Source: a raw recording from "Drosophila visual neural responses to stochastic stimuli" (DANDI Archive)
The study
The authors altered ion channel expression in single cell types of the fly's motion-detection circuit and asked how the timing of excitatory and inhibitory inputs relates to speed tuning. T4 (light edges) and T5 (dark edges) are direction-selective neurons that compare signals from neighbouring points in space.

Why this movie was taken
It is one of many recordings, from a female fly labelled as a genetic control (cac RNAi transgene, no target cell type), for comparison with manipulated flies. T4 and T5 in the optic lobe express GCaMP6f (brighter when calcium rises); two-photon imaging, 930 nm. Left: fluorescence. Right: dF/F against each pixel's 25th percentile in this clip, so mid-dark grey, not black, is no change. The session included isolated bars, but what was shown during this clip, and when, is not stored. Frames average 4 raw frames (about 0.31 s each at the stated 13 Hz; the series header says 3 Hz, taken as an error). The clip is the first 780 of 12762 raw frames, 0 to 59.69 s. Frames appear already motion-corrected; 66 raw frames were moved back, so black margins and jumps can occur. Horizontal stripes or uniform flicker are probably stray stimulus light. Scale not recorded; the view may be rotated or mirrored.

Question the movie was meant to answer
Do T4 and T5 calcium signals change during visual stimulation in a control fly, and if so where and when?

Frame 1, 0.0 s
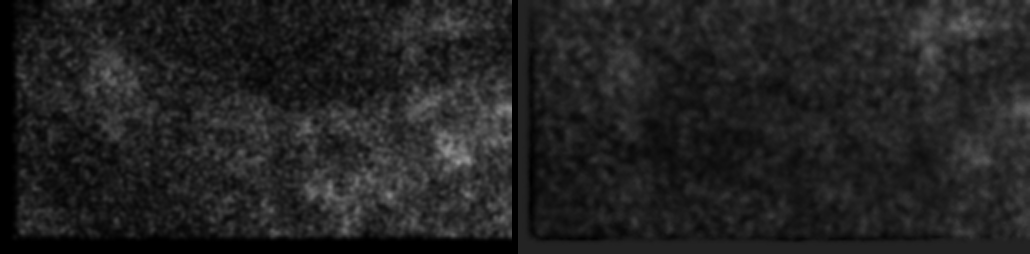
T4 and T5 neurons are the first strongly direction-selective cells in the fly's motion pathway. In other work, T4 dendrites in the medulla and T5 dendrites in the lobula combine excitatory and inhibitory inputs from neighbouring points in space. The relative timing of those inputs sets which direction and speed drive the cell, and both types send axons to four direction-specific layers of the lobula plate. Depolarisation opens voltage-gated calcium channels, and GCaMP6f reports the calcium rise. cac encodes the pore-forming subunit of such a channel, but with no cell type targeted here, the circuit should work normally and serve as the reference.

The labelled neuropil is now mostly quiet. GCaMP6f fluorescence is weak and patchy, strongest in a few clumps that are probably bundled neurites or terminals, with a label-poor region between them; individual cells and lobula plate layers cannot be told apart. Resting brightness mixes indicator level, neurite density and calcium, so a bright clump need not be active. In dF/F, most tissue lies near baseline, while several patches, clearest near one edge of the neuropil, sit modestly above it. These may be weakly active neurites, but one noisy frame cannot show whether a stimulus drives them.

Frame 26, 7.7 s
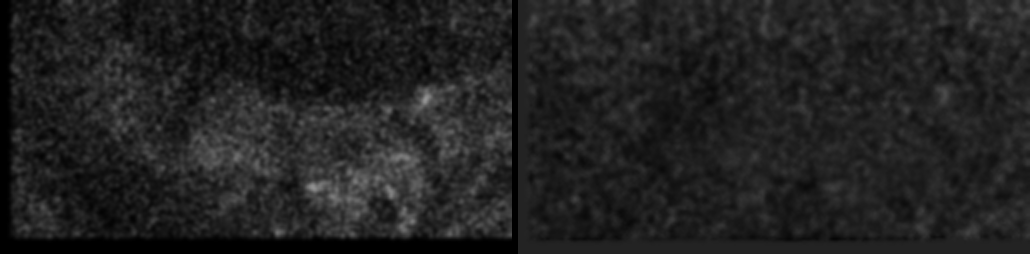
Small groups of T4/T5 neurites probably raise calcium at different times rather than the whole neuropil responding together. The clump that was bright at the start fades by about 2.5 s, while a neighbouring clump brightens by 1.2 s, stands out most around 2.5 s with a modest dF/F rise, and then declines. A third patch, farther along the neuropil, brightens at about 3.7 to 5.2 s and is weaker by 7.7 s. The elevated patches of the first frame have also fallen, which supports transient activity there.

T4/T5 are retinotopic, so this order could reflect a stimulus crossing neighbouring receptive fields, but separate stimuli or spontaneous activity would fit too. The second patch outlasts GCaMP6f's usual subsecond decay, suggesting sustained or repeated input. Slight tissue movement through focus could contribute. By 7.7 s dF/F is near baseline apart from one small spot at the neuropil border, also bright at 1.2 s.

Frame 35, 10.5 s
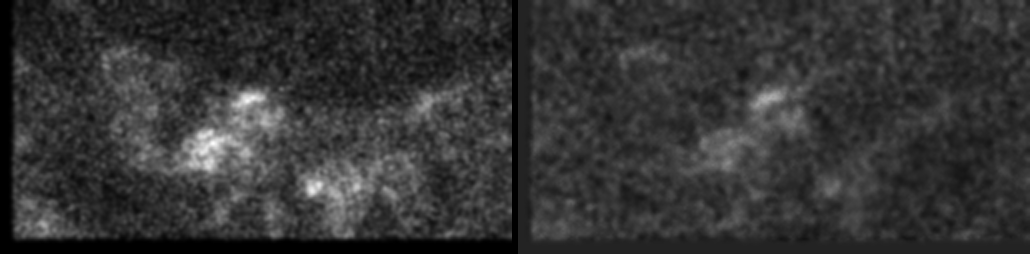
Several separate groups of T4/T5 neurites now raise calcium with overlapping timing, the strongest response so far, probably because something in the visual scene has just changed. After a quiet start, one clump begins to brighten at about 8.6 s and is clearly active by 9.2 s, together with a compact spot across a dimmer gap. A small patch at the neuropil border beside the first clump climbs steadily from about 9 s and is the strongest dF/F signal at 10.5 s, while the compact spot has levelled off. A fainter patch also rises around 9.8 to 10.2 s in the near arm, the stretch beyond the first clump on the side away from the gap.

Label-poor tissue also grows by roughly half from 8.3 s, probably stray light from a brightening screen. It adds a slight dF/F rise everywhere but not these compact patches. The near-simultaneous start in separated groups fits a large brightening region, or responses in different layers, better than one narrow edge on a single retinotopic strip. The build-up of one to two seconds probably reflects continuing input recruiting more neurites.

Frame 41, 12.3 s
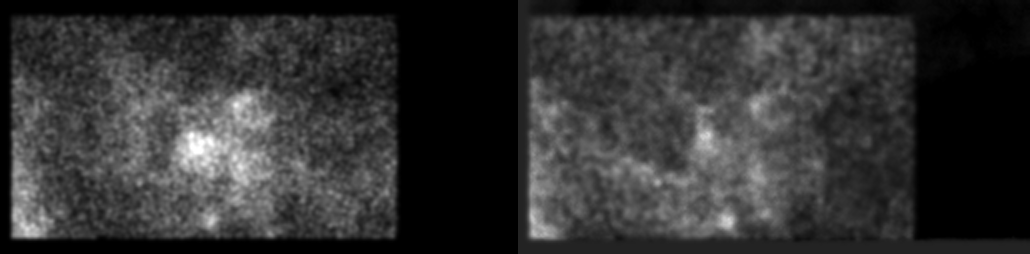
A wave of calcium probably starts through the T4/T5 neurites, passing from the near arm toward the central clump. The first, central clump and the border patch beside it stay elevated from the response that began near 8.6 s, while the compact spot across the gap fades. At 11.7 s a broad patch lights up in the near arm, doubling its fluorescence within one frame to about 190% dF/F, next to where a fainter response was around 10 s. It is already falling at 12.0 s, as the central clump climbs to about 230%. Neurites lighting up in turn are what an edge crossing neighbouring receptive fields would produce, and the speed suits GCaMP6f.

From 12.0 s part of the far side is missing after a large motion correction, but the central clump and border patch remain close to their earlier places. The loss therefore hides part of the neuropil without explaining the sequence. By 12.3 s some structure is blurred and a diagonal band appears in dim tissue, so misaligned or moved tissue probably contributes to the widespread rise there.

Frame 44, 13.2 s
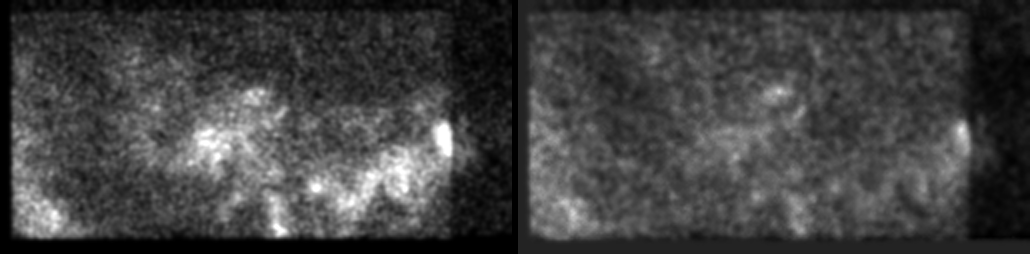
The calcium wave probably crosses the gap into the far arm, the stretch on the other side from the near arm, while a brief disturbance of the tissue distorts one frame. The near arm falls back by 12.6 s as the border patch beside the central clump peaks and neurites just across the gap rise to about 175% dF/F. At 12.9 s the next clump in the far arm is strongly raised, and by 13.2 s the brightest spot has moved on to the edge of the missing margin.

At 12.6 s the neuropil is reshaped and a diagonal band stands out in dim tissue. Sideways realignment does not restore the usual structure, so the tissue was probably moved or sampled unevenly for that moment. By 12.9 to 13.2 s the structure has returned, yet the central clump and border patch are still about 200% above baseline and the far arm keeps rising. Restored focus alone would not do this in such an orderly sequence, which fits an edge moving on across retinotopic space. The spot at the margin is incompletely imaged, so its true size is unknown.

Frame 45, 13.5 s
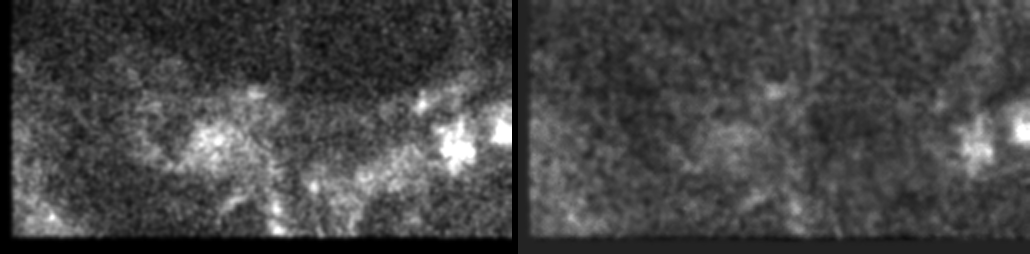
The calcium wave reaches the outer end of the far arm, where a group of T4/T5 neurites shows the strongest rise so far. With the margin filled in again, a lobed patch stands about 300% above baseline and a second one, cut off by the field edge, about 350%. The compact spot at the margin in the last note was probably part of the lobed patch, clipped by missing tissue, so this rise had begun by 13.2 s.

The adjoining stretch of the far arm has halved in dF/F since 12.9 s, so the active front has moved outward rather than the whole arm staying excited. Active neurites lie mostly in a strip deep to the border, while the border itself is less raised, perhaps because one set of dendrites or one lobula plate layer is responding. The central clump, border patch and thin bundle below keep their positions and remain about 190% above baseline, an afterglow of the earlier activity. An edge moving across these cells' receptive fields fits this better than spontaneous activity or a shift in focus.

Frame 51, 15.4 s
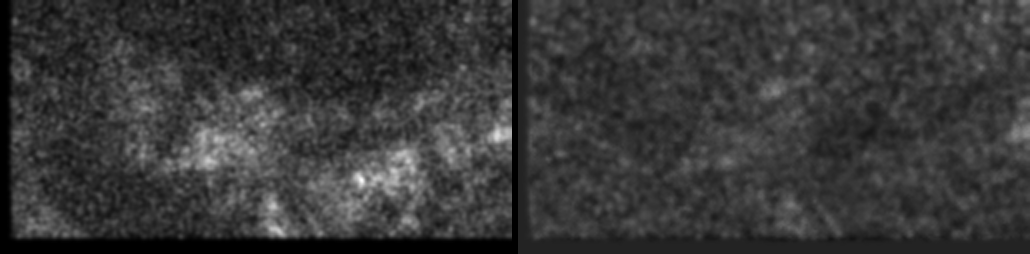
The T4/T5 neurites recover after the calcium wave, quickly where it passed last and slowly in the central clump. The lobed patch drops from about 300% to 120% dF/F within one frame (13.5 to 13.8 s), then declines over the next second or more. A one-frame drop is fast but possible for GCaMP6f after a very brief drive, especially when each frame averages about 0.3 s, and the surrounding neuropil keeps its structure. A small focus change could still exaggerate it.

The neighbouring neurites at the field edge are still at about 250% at 13.8 s, drop by 14.2 s and then stay near 150% to 15.4 s, which fits lingering or repeated calcium entry. The central clump and the border patch beside it fall gradually, from about 190% and 150% to 100%, with the thin bundle below following the same slow course. This outlasts GCaMP6f's usual subsecond decay, so these cells probably still receive input or clear calcium slowly. No new sequence crosses the neuropil.

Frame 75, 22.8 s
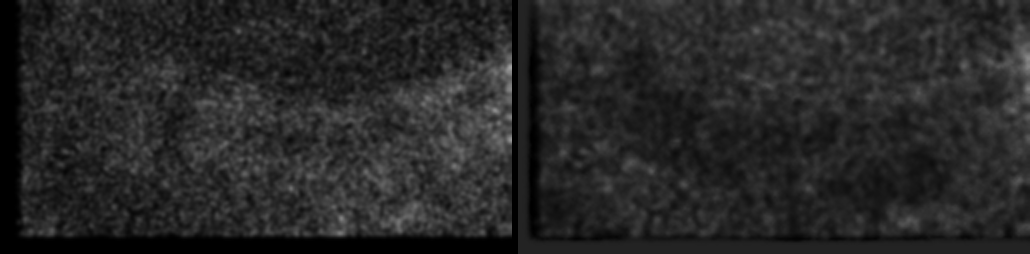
One group of T4/T5 neurites at the far-arm field edge probably undergoes repeated calcium rises while the rest of the circuit returns toward rest. It stays near 165% dF/F from 15.7 to 16.6 s, with a brief rise in adjoining neurites at 16.0 s, and dips at 17.2 s. It then peaks at 17.8 s, falls by 19.7 s, peaks again at 20.3 s (about 280%) and is weak by 21.8 s. The second peak comes without blurring and is barely echoed in its neighbours, so local calcium entry is likely, from local or spontaneous input. The peak at 17.8 s follows a blurred, displaced frame at 17.5 s, so movement may add to it.

The central and far-arm clumps meanwhile fade gradually to near baseline while much of their pattern persists, as expected if calcium is still falling after the earlier wave, although slow focal drift may add. At 22.8 s the pattern blurs into a haze and parts of the neuropil dip below baseline. This abrupt loss of structure suggests movement, so it should not be read as inhibition of T4/T5.

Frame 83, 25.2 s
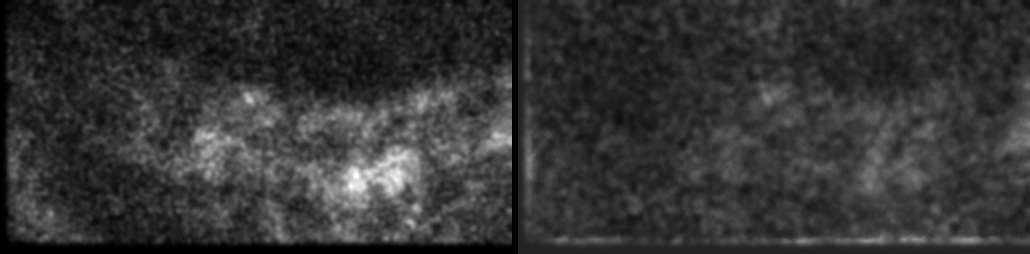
A second calcium wave probably runs through the T4/T5 neurites from the near arm toward the far arm, after a brief movement of the brain. At 23.1 s the tissue is still a diffuse haze, but from 23.4 s structure returns. A compact patch then rises in the near arm at 24.0 s and another farther toward the middle at 24.3 s. The central clump follows at 24.6 s, neurites on both sides of the gap at 24.9 s, and the inner far-arm clump at 25.2 s, when it stands about 120% above baseline and the near arm is quiet again.

Small sideways shifts accompany the first frames, but they are far shorter than the distance the active front covers. Tissue slipping through the plane therefore cannot readily explain the order, while an edge crossing retinotopic space can. The direction is that of the wave at 11.7 to 13.5 s. Stray light in label-poor tissue is falling now, whereas it rose before that wave, so a dark edge, and hence T5, is a reasonable guess.

The field-edge group peaks at 23.4 s, ahead of the wave. Refocusing may exaggerate that rise.

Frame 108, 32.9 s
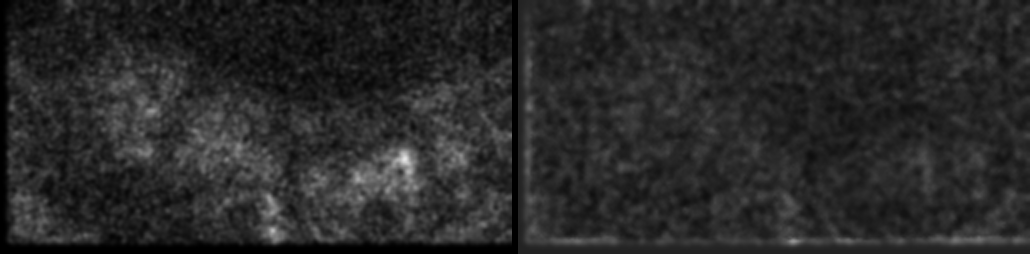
The second calcium wave finishes in the far arm, and a slower, weaker activation of T4/T5 neurites follows. At 25.5 s a bright strip on the far-arm border reaches about 190% dF/F, with the adjoining lobe raised. By 25.8 s the signal peaks at the field edge, and it is falling there by 26.2 s. This continues the outward order seen up to 25.2 s, as if an edge were leaving these receptive fields, and ends the field-edge group's high signal.

From about 26.5 s the near arm, the far-arm clump and a thin bundle in the gap become brighter. The bundle was already distinct near 13 s, so it is not newly revealed tissue. It climbs to about 120% dF/F around 29.2 s and falls to about 55% by 32.9 s; the near arm and far-arm clump also wane. Structure stays stable from 28 to 32.6 s, so this slow decline fits falling calcium better than tissue leaving focus, though a small change of depth during the frame jitter of 26 to 28 s is possible. The compact far-arm spot outlasts the rest, probably partly resting label.

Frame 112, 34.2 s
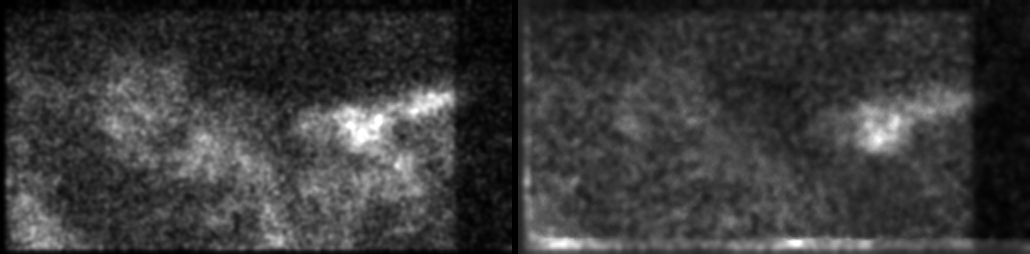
A third calcium wave probably starts in the T4/T5 neurites, this time at the outer end of the far arm and moving inward. The tissue blurs and shifts slightly at 33.2 s, then steadies. At 33.5 s an elongated patch lights up along the outer border of the arm. By 33.8 s it exceeds 300% dF/F and a second patch nearer the gap has joined it. At 34.2 s this inner patch is the strongest, while the outer one has weakened.

The order is opposite to the waves at 11.7 and 24.0 s, as expected if an edge now crosses the same receptive fields the other way. Here the activity is confined largely to the border strip, while the clump below it rises little. At 13 s the deeper strip was the more active. This fits separate T4/T5 layers for opposite directions. Label-poor tissue begins to brighten again, so a light edge, and hence T4, is likely.

The margin lost at 34.2 s removes part of the arm but does not show that the brain moved: the thin bundle and clumps remain close to their earlier places. The central clump rises modestly.

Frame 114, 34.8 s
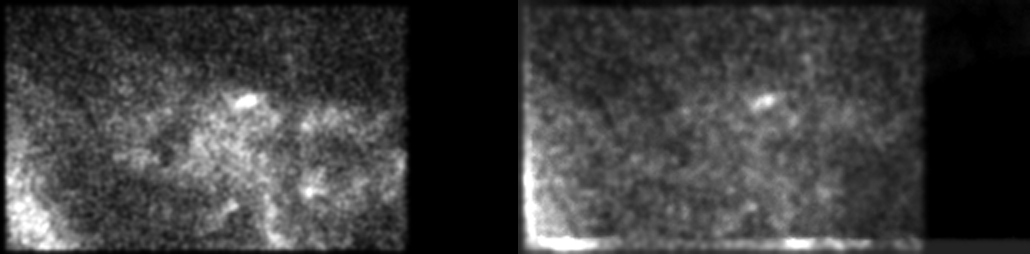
The third calcium wave crosses the gap from the far arm to the central clump. At 34.5 s the strongest T4/T5 neurites are those on the far-arm side of the gap, at about 300% dF/F. By 34.8 s they have halved, and a compact spot on the border of the central clump has jumped from about 80% to 310%. The central clump behind it is beginning to rise. The outer far arm is hidden by the widening missing margin, so its recovery cannot be followed.

The front keeps the inward direction seen since 33.5 s and advances by about one patch per frame, as an edge crossing neighbouring receptive fields would. Several neurites below the gap and the thin bundle keep their positions from 34.5 to 34.8 s, which argues against slippage. The margin reflects frames that had been shifted and then moved back, not necessarily a displacement of the brain.

Tissue in the corner beyond the near arm also brightens strongly. It lies off the main sequence and may be another part of the labelled cells or a change in the plane, so its source stays open.

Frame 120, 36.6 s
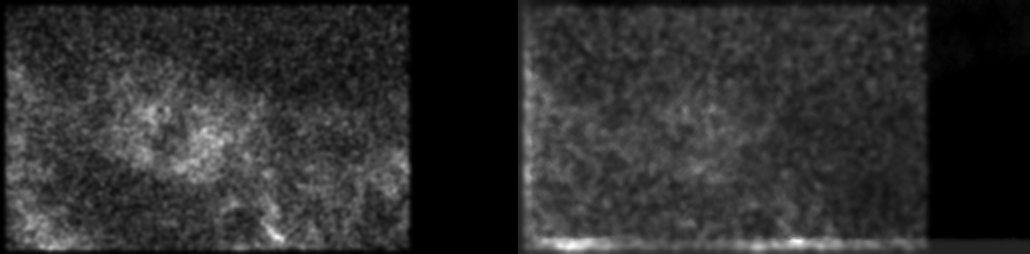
The third calcium wave passes through the central clump into the near arm and then dies away. The compact border spot has fallen by about a third at 35.1 s, as the central clump peaks at about 240% dF/F. The near arm peaks next, at about 180% at 35.4 s, and has halved by 36.0 s. The whole passage from outer far arm to near arm has therefore taken about 2 s, as an edge moving at steady speed across retinotopic space would require.

A diagonal band raised in dF/F beside the near arm at 35.4 s lies in normally dim tissue and fades by 35.7 s. A small sideways shift accompanies it, so movement probably accounts for the band, though not for the sequence. The central clump looks like a ring around a dim core as it brightens, probably because its outer neurites respond more strongly.

From 35.7 s the ring keeps its shape while its dF/F falls from about 180% to 115% at 36.6 s. A steady fall within fixed outlines fits slowly declining calcium after the drive has passed. The thin bundle stays visible throughout, so this tissue has not left the plane.

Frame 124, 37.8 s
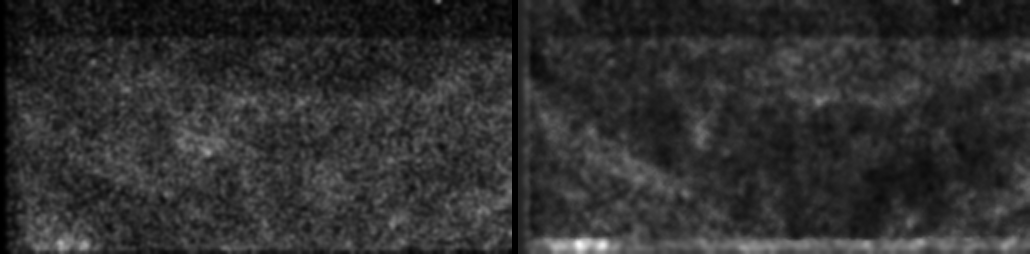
The brain has probably moved, taking the labelled T4/T5 neurites out of the focal plane, so this loss of signal should not be read as inhibition. The ring in the central clump holds its outline to 36.9 s, when it is still about 100% above baseline, but the thin bundle below it is already shorter and dimmer. At 37.2 s, as the frame is displaced, the ring becomes a compact patch with a short streak raised in dF/F. By 37.5 s the clump blurs, and by 37.8 s only a faint remnant and diffuse haze are left and the bundle is no longer distinct.

In dF/F, parts of the clumps fall below baseline while broad bands rise along their borders. Defocused or displaced neurites reaching normally dim tissue would do this, much as at 22.8 s. The streak could include a brief calcium rise, but its timing favours movement. No ordered sequence along the neuropil accompanies these changes, unlike the wave that has just passed.

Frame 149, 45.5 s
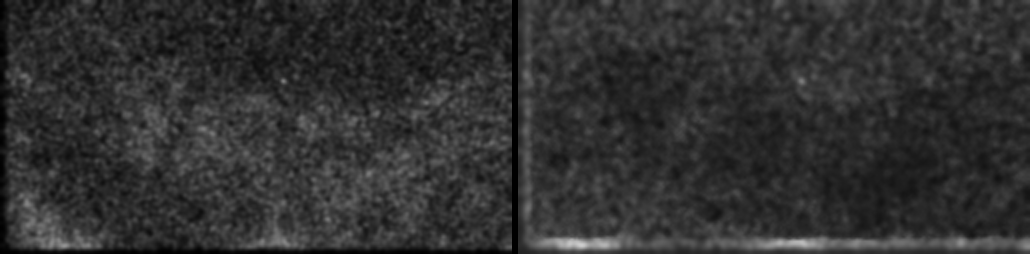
The T4/T5 neurites come back into the focal plane and then gradually become quiet, which supports the last note's view that their loss at 37.8 s was movement. By 38.5 s the central clump, with its dim core, and the far-arm clump are distinct again. dF/F is modest in the central clump (about 85% at 39.1 s) and low in the far arm. One patch on the far-arm border beside the gap stands about 100% above baseline from 38.5 to 39.7 s. It falls to about 30% by 40.9 s while neighbouring neurites remain visible, so a local calcium rise lasting about two seconds is likely.

From 40.3 to 45.5 s both clumps fade together to near baseline. The pattern of the neuropil is largely preserved meanwhile, and label-poor tissue stays bright, so neither lost focus nor dimming light readily explains it. A slow return of calcium to rest is the simpler reading; some focal drift may add to the blur of fine structure. The corner tissue beyond the near arm stays fairly bright, which argues against uniform bleaching. No ordered, stimulus-like sequence appears, even though the scene is probably still bright.

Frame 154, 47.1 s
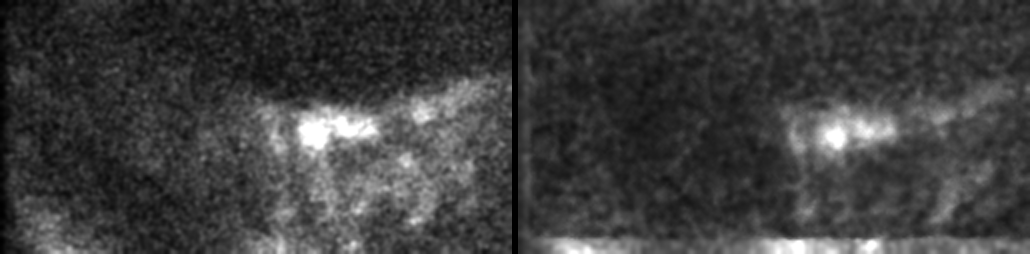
A wave of calcium sweeps through the T4/T5 neurites from the far arm toward the central clump, very probably driven by a moving edge. The far-arm border begins to brighten at the field edge by 45.8 s and is clearly raised there at 46.2 s. By 46.5 s a compact spot and the strip behind it are raised, and by 46.8 s they exceed 300% dF/F as a fainter patch appears ahead. At 47.1 s the neurites around that patch are the strongest, at about 350%, while the far-arm border has fallen to about 135%.

The spot stays nearly in place from 46.5 to 46.8 s, so neurites are lighting up in turn rather than sliding past. The drop by more than half in one frame shows how briefly each group is driven. Thin strands below the border brighten too, perhaps processes of the same cells, while the near arm and central clump remain quiet. The direction and the preference for the border strip match the wave of 33.5 to 35.4 s, so the same layer may be responding, this time probably to the opposite contrast.

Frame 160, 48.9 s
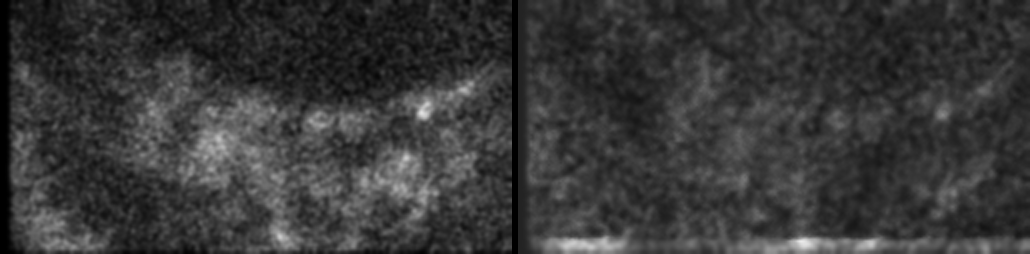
The calcium wave continues through the T4/T5 neurites from the far arm across the gap and into the central clump, then weakens, as an edge crossing retinotopic space would produce. At 47.4 s the raised dF/F spreads along the clump's border (about 215%) and into a strand below it, while neurites beside the gap stay near 375%. By 47.7 s those have halved and the central clump reaches about 145%. The near arm rises only slightly at 48.0 to 48.3 s, with a faint streak outside its border, so the response is much weaker at this end. The bundle below stays in place, which argues against slippage.

The same direction and pace were seen from 33.5 to 35.4 s, and the opposite direction from 24.0 to 25.8 s. Label-poor tissue now dims, as it did during that opposite wave, so a dark edge, and hence T5, is likely. By 48.9 s the central clump, bundle and borders are still 70 to 90% above baseline, probably lingering calcium. A far-arm border spot brightens again briefly at 48.3 s.

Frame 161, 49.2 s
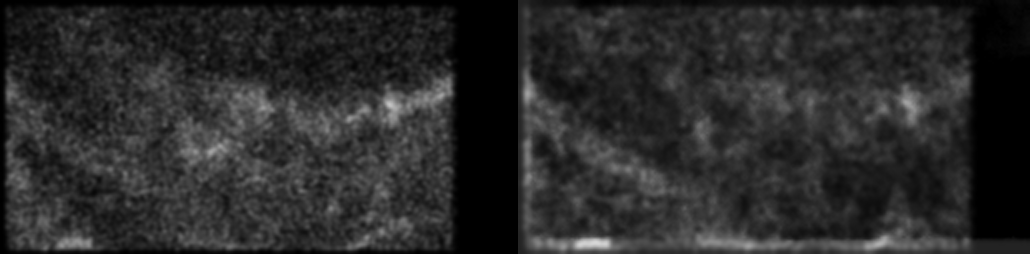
The brain has probably moved abruptly, so this step mostly shows displaced tissue rather than T4/T5 neurites responding. As the frame is displaced, the far-arm clump and the thin bundle below the central clump lose their structure within 0.3 s, and the central clump shrinks to a few fainter patches. GCaMP6f decay could dim neurites this fast, but the clumps and bundle all lose their shape together, and the lingering calcium signal of 48.9 s vanishes from both arms at once.

The far-arm border spot becomes broader and lies nearer the gap, as a sideways shift would produce. Its higher dF/F despite weaker fluorescence suggests that bright neurites now overlie a normally dimmer place, although a small calcium rise could add to it. Sideways shift alone does not recover the usual pattern, so some change of depth is likely too. A diagonal band also appears in dim tissue beside the near arm, like those at 12.6 and 35.4 s. No ordered sequence runs along the neuropil here, which separates this event from the wave that preceded it.

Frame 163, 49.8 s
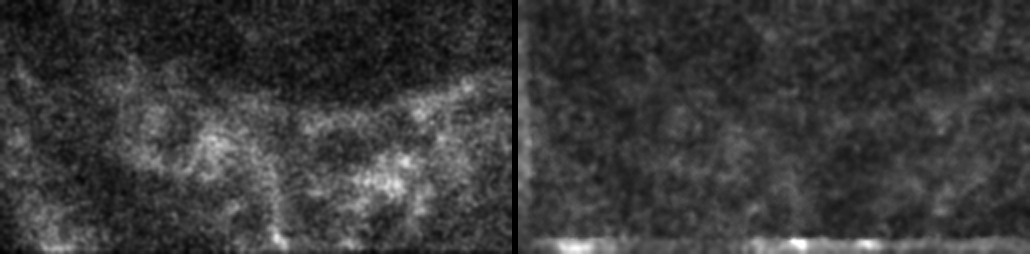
The T4/T5 neurites are probably returning to their usual focal plane, so this sharp brightening in fluorescence is not a new burst of activity. At 49.5 s the far arm is still a diffuse strip along the neuropil border. By 49.8 s the far-arm clump, the central clump with its dimmer core and the thin bundle below it are all distinct again. Their dF/F, roughly 70 to 95%, is close to what it was in the central clump and bundle just before the movement, as expected if the same lingering calcium signal has come back into view. The bright lower margin is where tissue is often missing, so its baseline is unreliable.

The diagonal band beside the near arm weakens by 49.5 s and is gone by 49.8 s as this structure returns, which supports the last note's view that it came from movement. The far-arm border spot also loses most of its raised dF/F over the same 0.6 s. Refocusing explains this, although decay of a small calcium rise would fit too.

